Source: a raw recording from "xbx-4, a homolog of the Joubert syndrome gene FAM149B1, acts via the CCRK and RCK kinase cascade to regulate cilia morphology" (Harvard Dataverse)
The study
The authors examine XBX-4, the worm homolog of the Joubert syndrome protein FAM149B1, in sensory cilia. The collection holds GFP time-lapses of amphid, phasmid and AWA cilia in wild type and dyf-18 mutants, made for kymographs and particle velocity measurements. All deposited recordings are included, also those filed as not moving or discarded, so movement should not be assumed.

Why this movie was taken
It is one of the AWA recordings in the dyf-18(ok200) mutant; DYF-18 is the worm CCRK kinase. It shows the head of a live worm at the cilia of the AWA olfactory neuron. Grey is XBX-4::GFP, from a gpa-4-derived AWA promoter (promoter and tag order inferred from the file name). Dendrites and tissue autofluorescence may also appear; nothing is labelled. Single plane, one channel (488 nm), 253 frames 0.301 s apart, 0 to 75.8 s, 0.133 µm per pixel, full field 512 x 512 px. No stimulus is recorded; age, immobilisation and body orientation are unknown. Lightly smoothed, fixed contrast with gamma 0.5 (brightest spots may clip), no bleach correction. The stack was probably motion-aligned: shifting black edges and whole-image jumps or rotations may be artefacts.

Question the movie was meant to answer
Where is XBX-4::GFP in AWA cilia of a dyf-18 mutant, and does any of the signal move along them during the recording?

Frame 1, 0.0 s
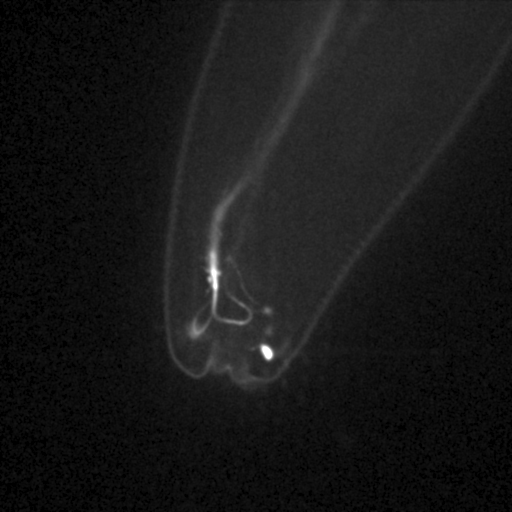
The AWA neuron sends a dendrite to the nose, where it ends in a sensory cilium whose receptors detect attractive odours. In wild-type worms this cilium typically splits into many fine branches enclosed by the amphid sheath glia (PMC3965213). Kinesin-driven intraflagellar transport (IFT) carries cargo outward along ciliary microtubules and dynein returns it. In other work, the kinase DYF-18 and its partner DYF-5 limit cilium length and tune IFT and microtubule stability (PMC9391949). This recording asks where XBX-4 sits without DYF-18, and whether any of it travels.

At this moment XBX-4::GFP fills the cell unevenly. It is weak along the dendrite and rises sharply over a segment of roughly 5 µm with short side projections, probably the dendritic ending and ciliary base. It then continues into a narrower shaft and its processes, so the protein is not excluded from the cilium. One process curves back toward the head, and others bend into a loop on the opposite side. The small number of branches may reflect the mutant, but curving back does not by itself, because AWA branches also turn back in wild-type recordings of this set, and a single plane may hide branches. A fainter thin process nearby may belong to the other AWA. The intense isolated spot near the nose tip has no visible connection to this cilium and remains unidentified. A single frame cannot show transport.

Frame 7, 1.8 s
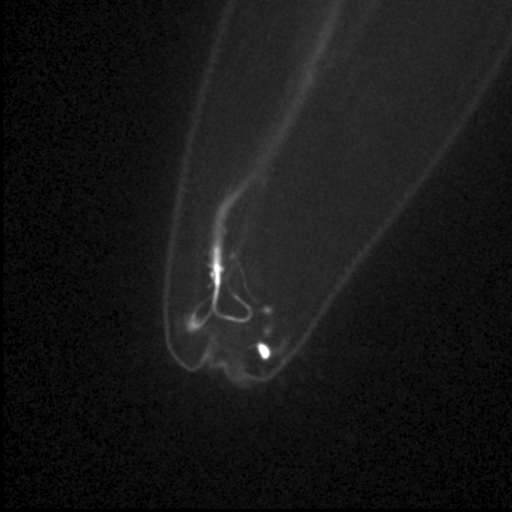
XBX-4 is already travelling in the outer cilium. Over 1.8 s, faint peaks on the loop's first limb and on its returning limb each advance about 0.7–0.9 µm away from the base, roughly 0.4–0.5 µm/s. Another moves at about 0.4 µm/s along the returning limb of the recurved process. Each keeps moving relative to the loop's own bend, so these are probably cargo carried along microtubules by anterograde IFT, at the slow end of the roughly 0.5–1.5 µm/s known from other worm cilia. The basal segment stays brightest and its side projections keep their places, which suggests fixed membrane protrusions and a stationary pool.

The head flexes slightly at the same time. The lip on this AWA's side draws gradually backward by about 1 µm, the ciliary base and shaft go with it, and the dendrite bends more sharply behind them. These parts move by different amounts, so this is uneven tissue bending, probably from weak head or lip muscle contraction. The loop tilts as its attached shaft moves, which need not mean that the cilium is growing or remodelling.

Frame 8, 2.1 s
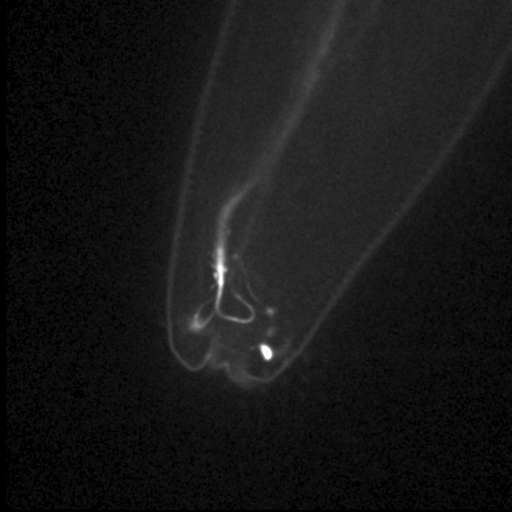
The head and everything in it shifts sideways together by roughly 0.4 µm in 0.3 s: lip, dendrite, ciliary base, loop and the isolated nose-tip spot all go the same way. Because a dark margin widens at the trailing edge by the same amount, this is realignment, unlike the earlier uneven bending, and says little about muscle. The dendrite's bend is kept, so the head seems to be holding its flexed posture.

Relative to the shaft, XBX-4 stays concentrated in the probable dendritic ending and ciliary base, with the same side projections. The peaks creeping along the loop would advance only about 0.15 µm in this time, too little to judge on its own.

A faint strand running back from the dim spot beside the thin process is now a little clearer, probably through a slight change of focus. Its dendrite-like course modestly supports a second AWA ending there.

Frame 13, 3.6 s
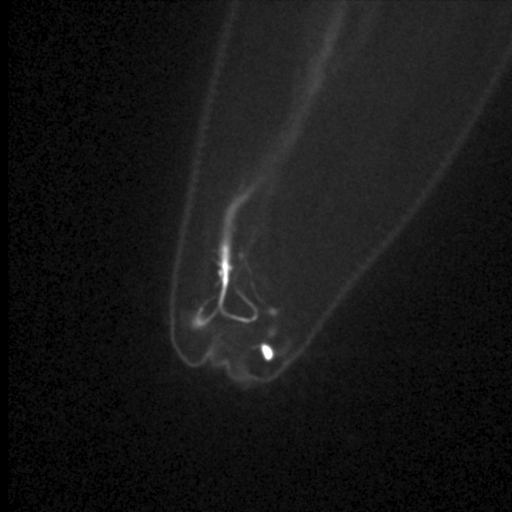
The head resumes its slight flexion, so the posture that seemed to be held at 2.1 s was at most a brief pause. Over 1.5 s the lip on this AWA's side draws back a little more. The ciliary base and shaft travel gradually with it, about 0.7 µm backward and inward, while the nose-tip spot barely moves. That unequal displacement cannot come from realignment alone and fits continuing weak contraction of head or lip muscle. The loop tilts further because its attached shaft is pulled back more than its far bend, and the dendrite behind the bend looks dimmer, probably because it is tilting out of focus.

XBX-4 remains concentrated in the same basal segment, and the side projections ride along with it, again as fixed protrusions would. In the outer cilium its peaks keep moving away from the base: two on the loop's first limb advance by roughly 0.4–0.7 µm, one on the returning limb by about 0.8 µm, and the bright patch on the recurved process also slides along its returning limb. Anterograde transport at about 0.3–0.5 µm/s fits these steps, and shows that cargo enters both processes.

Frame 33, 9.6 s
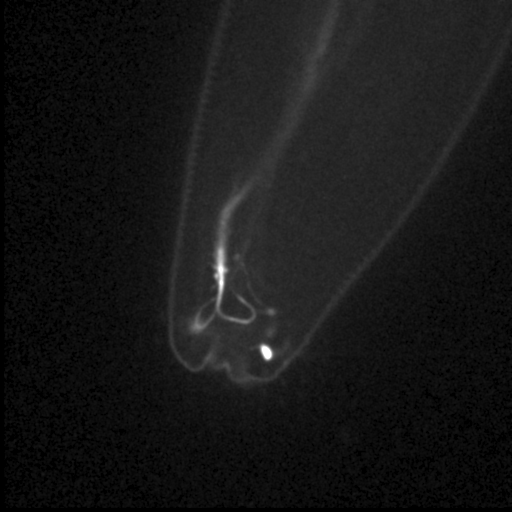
XBX-4 now makes its longest visible journey so far. One peak travels about 3.3 µm in 6 s, round the loop's far bend and up the returning limb, and a second follows it for about 2.2 µm to the bend. That is roughly 0.35–0.55 µm/s, always outward, so the brighter stretch on the returning limb is arriving cargo, probably on anterograde IFT trains. The base does not drain meanwhile, and its side projections remain beside the same segment. The basal pool is therefore large or replenished compared with what leaves.

The head flexion stops deepening and then reverses. The ciliary base holds nearly the same position until about 7.5 s. By 9.6 s it has moved back outward and forward by roughly 0.8 µm, and the lip on this side has re-extended by about 0.6 µm while the nose-tip spot barely moves. Head or lip muscle is probably relaxing, with elastic cuticle and tissue restoring the earlier shape. The loop flattens slightly as its attached shaft is carried forward, which supports passive deformation and not ciliary growth.

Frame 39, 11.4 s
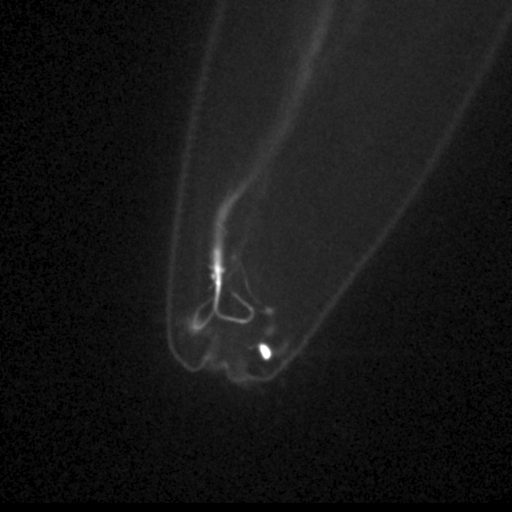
The outward XBX-4 traffic continues. The leading peak on the loop's returning limb advances about another 1 µm in 1.8 s, at 0.5–0.6 µm/s, and nears the limb's traceable end, while the next one comes round the bend at about 0.4 µm/s. The leading peak moves faster than cargo on the first limb, as if transport speeds up toward the distal cilium. Two peaks in the basal segment, about 1.7 µm apart, hold their spacing and their places beside the side projections. A stationary pool, perhaps tethered at the base, therefore coexists with moving cargo.

The head also turns slightly. Relative to the nose, displacement grows steadily with distance, from about 0.4 µm at the ciliary base to 0.7–0.9 µm in the dendrite and body wall farther back. This is nearly a rigid rotation of about one degree. Because the image borders stay parallel, alignment has shifted the frames without rotating them, so this is a real head swing, though too uniform to point to a local muscle contraction.

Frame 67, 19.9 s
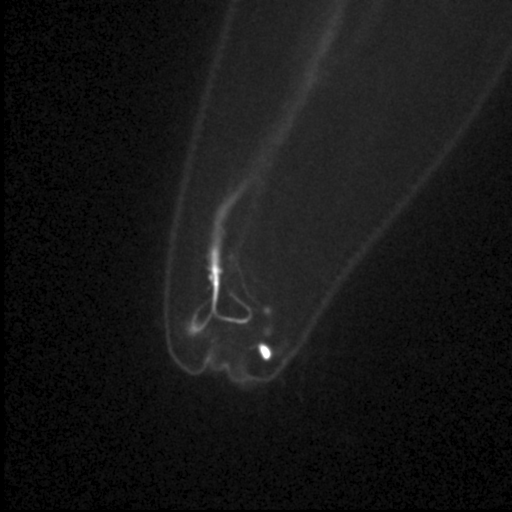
XBX-4 leaves the base and travels the whole cilium at speeds that depend on place. A peak just beyond the compact basal signal creeps along the shaft at only about 0.1–0.15 µm/s. A broad, bright group crosses the loop's first limb at 0.35–0.4 µm/s, and another peak moves along the returning limb at 0.3–0.5 µm/s. In other worm chemosensory cilia kinesin-II likewise crosses the transition zone at about 0.1–0.35 µm/s and then speeds up (PMC11043347), so anterograde IFT leaving a slow proximal region is a reasonable reading. Both basal peaks keep their spacing beside the same side projections.

The worm's head bends slowly over these 8.5 s. The body wall and dendrite farthest back swing about 1.3–1.5 µm away from this AWA's side, the middle of the dendrite hardly moves, and the ciliary base shifts about 0.3 µm the other way. A rigid turn could not do this, so the tissue is flexing. Slow, weak body-wall muscle activity is likely, though passive recoil could look similar. The cilium rides along with its loop and recurved process preserved.

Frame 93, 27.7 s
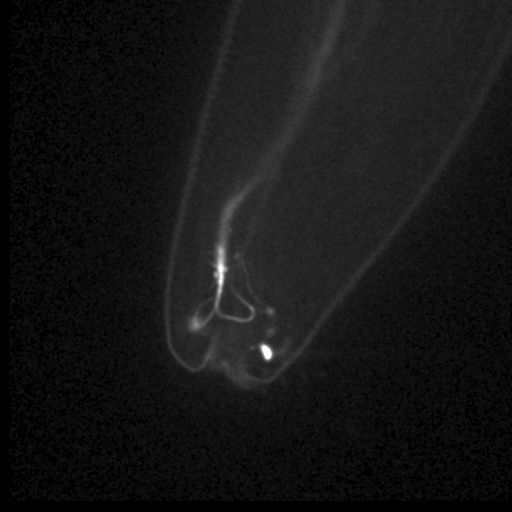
A bright group of XBX-4 rounds the loop's far bend and starts up the returning limb. It covers about 2 µm in 7.8 s and slows to roughly 0.25 µm/s on the curve, perhaps because the microtubules bend or end there. On the shaft one bead advances about 1 µm at 0.15 µm/s and a second follows more slowly behind, so the beaded look of the shaft is cargo queuing outward. An earlier peak reaches the traceable end of the returning limb by about 21 s. XBX-4's basal peaks keep their spacing.

The free end of the loop becomes traceable about 1 µm farther back by roughly 25 s. Ciliary growth this fast is implausible, and a slight change of focus is likelier.

The head's rear drifts back about 1 µm toward this AWA's side until 26 s while the cilium is nearly still. In the last second or so the ciliary base moves about 0.7 µm inward and slightly backward and the lip on this side draws back. This repeats the earlier uneven bending, so weak, intermittent contraction of head or lip muscle is likely. The shaft tilts because its base moves farther than its junction with the loop.

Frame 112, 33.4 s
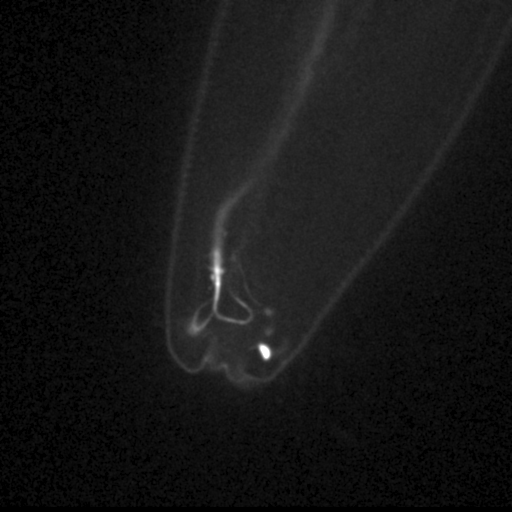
XBX-4 cargo passes from the shaft into the loop. A bead that had crept along the shaft crosses the junction at about 30 s and speeds up to nearly 0.3 µm/s, while the bright group beyond the bend advances about 1.6 µm up the returning limb. That advance explains why the stretch nearer the bend is bright, so the limb itself need not have shortened. A fainter streak runs the other way, from near the bend toward the junction between about 27 and 31 s at roughly 0.7 µm/s, the first sign of retrograde, probably dynein-driven, transport. XBX-4's two basal peaks remain about 1.7 µm apart beside the same projections, so the basal pool persists while cargo leaves it.

The head's brief flexion deepens slightly, then relaxes. Until about 30.7 s the ciliary base creeps up to half a micrometre further inward, then it returns outward and forward as the lips re-extend, probably by muscle relaxation and elastic recoil. In the last second the body wall and dendrite farther back swing about 1 µm toward this AWA's side relative to the nose, a real turn of the head, since alignment does not rotate the images.

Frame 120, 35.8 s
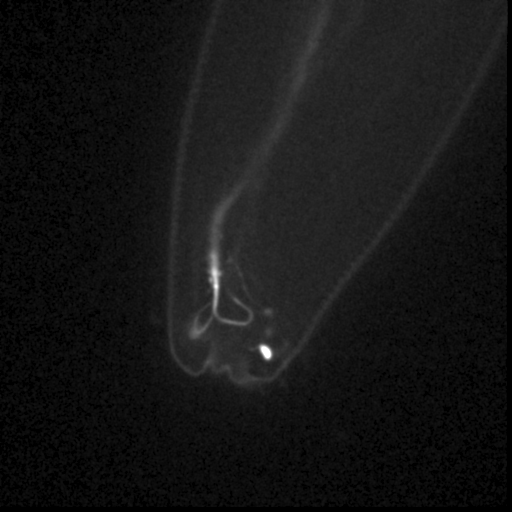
The outward flow of XBX-4 goes on unchanged through another change of head shape. Over 2.4 s one peak moves about 0.7 µm along the loop's first limb, the bright group moves a similar distance up the returning limb, and a bead follows on the shaft at about 0.1–0.15 µm/s. Their speeds, 0.3–0.4 µm/s in the loop, are unaffected as the tissue bends, so this is movement within the cilium and not tissue displacement. XBX-4's two basal peaks stay about 1.7 µm apart beside the same projections.

The worm's head finishes relaxing from its brief flexion. The lip on this AWA's side extends about another 0.3–0.4 µm forward, and the ciliary base moves about 0.4 µm forward and outward. The loop's bend shifts less, so the shaft becomes more upright and the loop deforms passively. The body wall and dendrite farther back swing about 0.8–1.1 µm toward this AWA's side relative to the nose. Declining muscle tension with elastic recoil probably explains this recovery, and the dark margin shows only that the frames were shifted to keep the nose in place.

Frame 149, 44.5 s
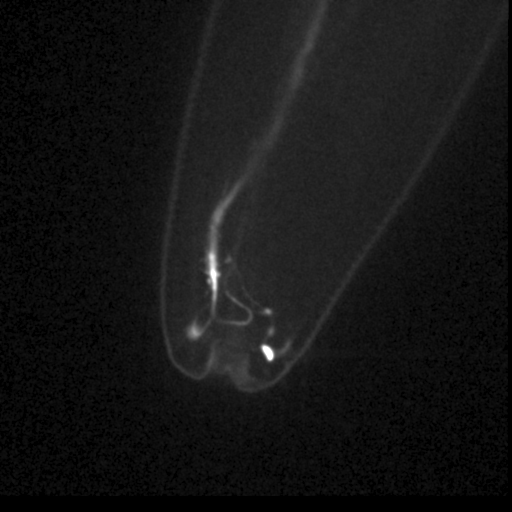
XBX-4 moves in both directions during this interval. One peak travels about 2.8 µm along the loop's first limb at roughly 0.3 µm/s, and the bright group reaches the end of the traceable returning limb by about 39 s. Between about 37.5 and 41 s a fainter streak then runs back from that distal region toward the bend at about 1.1 µm/s. It is several times faster than the outward peaks, as dynein-driven retrograde IFT would be, and its timing suggests that some arriving material was turned around. A further peak enters the recurved process after about 40 s.

The worm's head shifts relative to the focal plane, most clearly after 43 s, probably by a slight roll or tilt. The body wall on this AWA's side lies about 1 µm farther out and the lips reach farther forward, while the opposite wall barely moves near the nose. The dendrite and rear of the basal segment brighten while the distal shaft and near limb of the loop dim. Separate structures sharpen at the same time, so this is focus and not XBX-4 returning to the base. The compact peak at the start of the shaft blurs into the base, and another stands out about 2 µm behind.

The faint process now reaches a sharper spot, and the nose-tip spot has a curved strand. Both may belong to the other AWA cilium, seen partly end-on.

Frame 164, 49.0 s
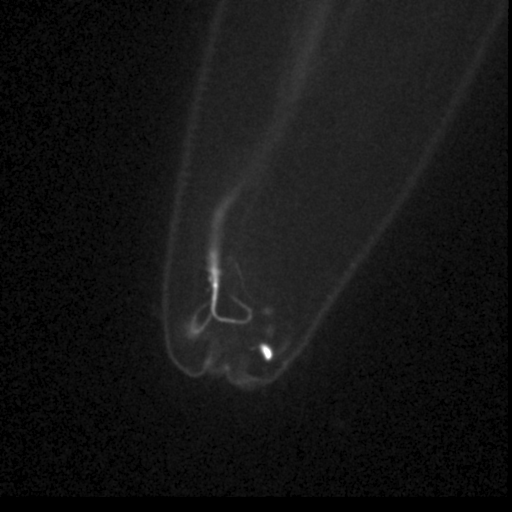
The worm's head continues its shift relative to the focal plane until about 46 s, then reverses abruptly within a second and stays nearly steady. The lips end about 1 µm farther back and the wall on this AWA's side lies slightly inward, undoing the change seen at 44.5 s. A quick roll or tilt back is plausible, but refocusing of the microscope could look the same.

In AWA, the dendrite and basal segment dim while the shaft and loop sharpen. Because the other AWA's probable endings fade in the same step, this is a change of plane and not XBX-4 leaving the base for the cilium. The recurved process, which had condensed to a spot by 46 s, now resolves into two limbs meeting near the lip. That spot was therefore probably a bend seen end-on, not accumulated XBX-4.

Transport survives the change of view. The peak that was on the loop's first limb is picked up again near the far bend, about 1 µm farther along, as expected at 0.25 µm/s. Another is moving out along the recurved process. A compact XBX-4 peak just beyond the side projections stays put, and a bead on the shaft beyond it creeps outward at under 0.1 µm/s.

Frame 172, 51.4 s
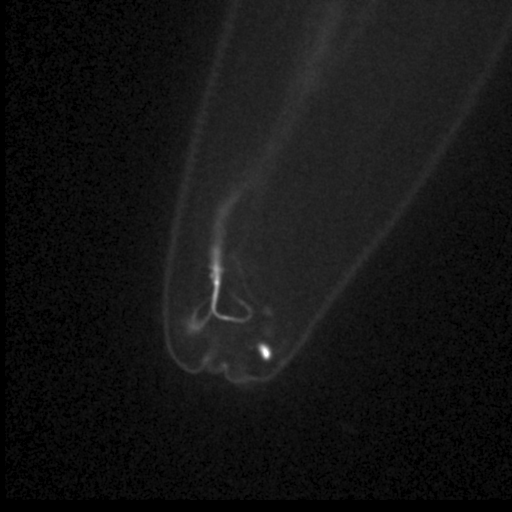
The worm's nose swings slowly toward this AWA's side. The head is almost still until about 49.9 s. Over the next 1.5 s the body wall and dendrite farther back move about 1–1.3 µm away from this side relative to the nose, a turn of about two degrees. The dark margin opens because the frames were shifted to follow the moving nose, without rotation, so the turn is real. The lip on this side and the ciliary base draw back by roughly 0.3–0.5 µm and the shaft tilts. A bend toward the side that shortens fits weak contraction of head or body-wall muscle there.

XBX-4 rides along with the turning cilium and also moves within it. A patch on the loop's first limb has left the junction and advances about 0.5 µm, roughly 0.25 µm/s, while another peak rounds the far bend. These are outward cargo and not focus changes, which would not shift steadily along the limb. The compact peak keeps its place just beyond the side projections, with a second about 1.7–1.9 µm behind it, a spacing close to that before the view changed, which supports a stable basal pool.

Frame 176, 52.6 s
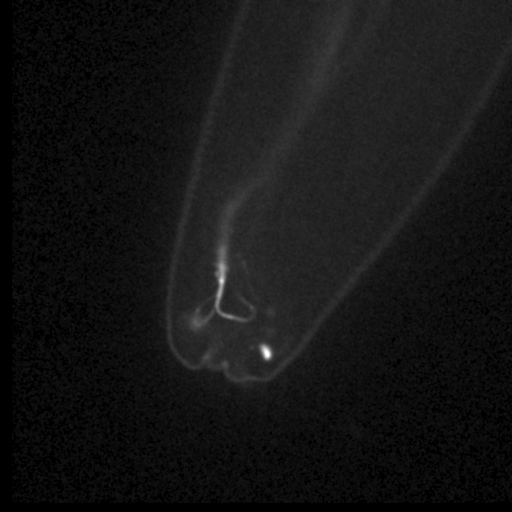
The worm's head keeps bending the same way. Over 1.2 s the body wall and dendrite farther back move another 1.1–1.5 µm away from this AWA's side relative to the nose. The ciliary base moves gradually about 0.7 µm inward and slightly backward, more than a rigid turn would give, as the lip on its side draws back by up to 0.5 µm. Pulling by head or lip muscle on this side is probable.

XBX-4's compact basal peak stays just beyond the side projections. The patch on the loop's first limb shifts only about 0.2–0.3 µm outward. In so short a time that could be mistaken for standing still, but it continues the steady advance of about 0.25 µm/s already under way, so slow cargo remains the better reading. The small spot on the returning limb near the bend is the peak that has just come round from the first limb and is now moving slowly through the curve.

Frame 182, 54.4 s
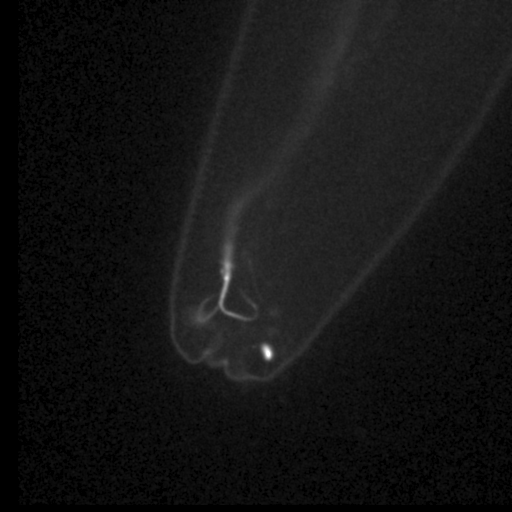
The worm's head keeps up its slow bend, and the lip on this AWA's side is still pulling in. Over 1.8 s that lip draws back by about 0.7 µm, and the ciliary base moves gradually about 0.6–0.7 µm inward and 0.3 µm backward. The widening dark margin reflects frames shifted to keep the nose in place, so the nose is swinging toward this side, which favours weak contraction of head or lip muscle there. The shaft and its junction with the loop move most with the base, whereas the loop's far bend moves less, so the loop is slightly compressed passively.

XBX-4's compact peak stays just beyond the side projections, with the second peak about 1.6 µm behind. Beyond it cargo still creeps outward. A bead on the shaft advances about 0.4 µm, and the bright patch on the loop's first limb advances about 0.6 µm and spreads as it goes, at 0.2–0.3 µm/s. The small spot beyond the bend moves hardly at all, so cargo appears to slow or pause at the curve.

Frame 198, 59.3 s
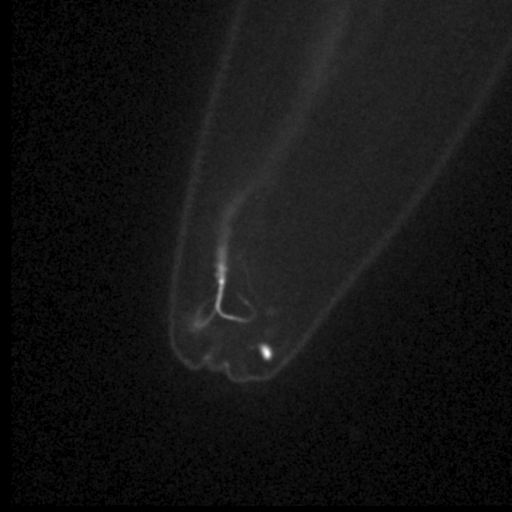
XBX-4 keeps moving outward at three places at once over these 4.9 s. A bead advances about 0.9 µm along the shaft toward the junction, a peak on the loop's first limb moves about 0.8 µm toward the bend, and the spot beyond the bend resumes, going about 1 µm up the returning limb. Speeds are roughly 0.15–0.25 µm/s, the slower end of what this cilium has shown. The fresh patch near the loop's start and the sharper spot on the returning limb are therefore cargo in passage, likely on anterograde IFT trains. The compact peak stays just beyond the side projections, with the second about 1.6–1.9 µm behind, so the persistent basal pool outlasts this traffic, though it could exchange molecules unseen.

The worm's head holds its flexed posture, then relaxes. The ciliary base drifts only slightly until about 58.4 s. In the last second it moves outward and forward, while the lip on this AWA's side re-extends, by about 0.8 µm over the whole interval. The shaft becomes more upright as the body wall and dendrite farther back swing some 1.2–1.5 µm back toward this side. Falling muscle tension with elastic recoil is likely, and the narrowing dark margin marks the nose returning.

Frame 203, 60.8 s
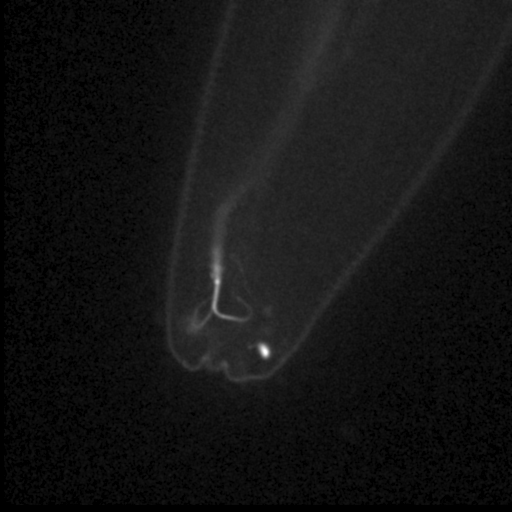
The worm's head continues its slow recovery from flexion. Over 1.5 s the body wall and dendrite swing about another 1 µm toward this AWA's side, in small gradual steps. The ciliary base moves about 0.6 µm outward and the nose-tip spot about 0.3 µm the same way. Displacement that grows away from the nose is a slight turn, and the narrowing dark margin follows the nose swinging back. Falling body-wall muscle tension is likely.

XBX-4's compact peak rides along just beyond the side projections, with the broader signal still behind it. The peak on the loop's returning limb moves about 0.6 µm farther from the bend, at about 0.4 µm/s, and dims as it goes. The next one approaches the bend along the first limb, and the bead on the shaft nears the junction. Cargo is leaving the bend outward rather than fading in place.

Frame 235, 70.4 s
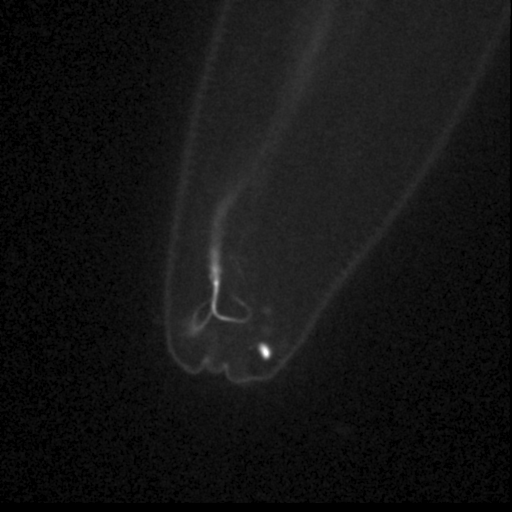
With the cilium almost still, XBX-4 transport is clear. One peak covers about 4 µm in 9.6 s. It moves slowly on the loop's first limb, rounds the far bend at about 65 s, then runs up the returning limb at 0.5–0.6 µm/s. Ahead of it, the previous peak passes toward the limb's end by about 62 s. Behind it, a bead on the shaft moves outward at only 0.1–0.2 µm/s. The gain in speed from shaft to distal limb repeats what earlier peaks did, so it is a property of this cilium. Slow release from a crowded proximal region or a change of motor could explain it.

The compact peak stays just beyond the side projections, with the broader signal still about 1.8–2 µm behind. A persistent basal pool therefore coexists with outward traffic that is slower than typical IFT.

The head settles after its flexion. The body wall and dendrite farther back swing about 0.7–1.1 µm further toward this AWA's side, the ciliary base moves only about 0.3 µm, mostly early, and the lip on this side extends up to 0.5 µm forward, probably through residual muscle relaxation or elastic recoil.

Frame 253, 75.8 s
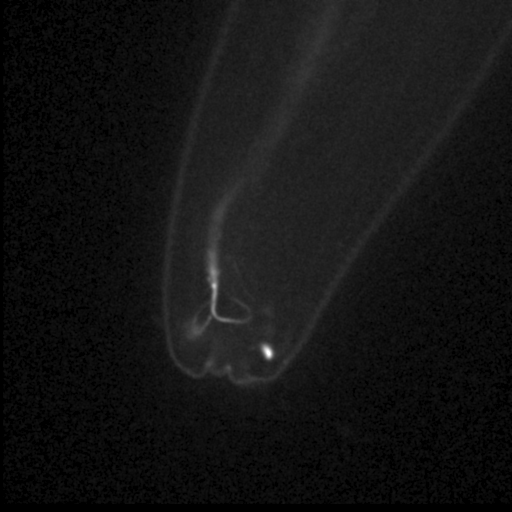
The last tracked XBX-4 peak climbs the loop's returning limb at about 0.5 µm/s until roughly 73 s. It is the spot that brightens near 71.3 s, and its path runs back along the limb to the bend. On the shaft a bead still creeps outward at about 0.2 µm/s. The compact peak advances together with the side projections, so its own shift is tissue displacement.

The worm's head bends gently once more as the recording ends, mostly after about 73 s. The wall on this AWA's side bulges outward by about 0.5 µm near the ciliary base but lies about 0.7 µm inward farther back, while the opposite wall moves inward. A rigid turn would not increase curvature like this, so weak muscle activity or passive recoil is likely. The ciliary base moves about 0.4 µm outward and forward as the shaft junction shifts less, so the shaft becomes more upright and looks slightly shorter.

Over the whole recording, XBX-4 keeps a stationary pool at the base and is carried slowly outward along shaft, loop and recurved process, with two faint, faster returns. Without a matched wild type, neither this speed nor the cilium's shape can be attributed to losing DYF-18.

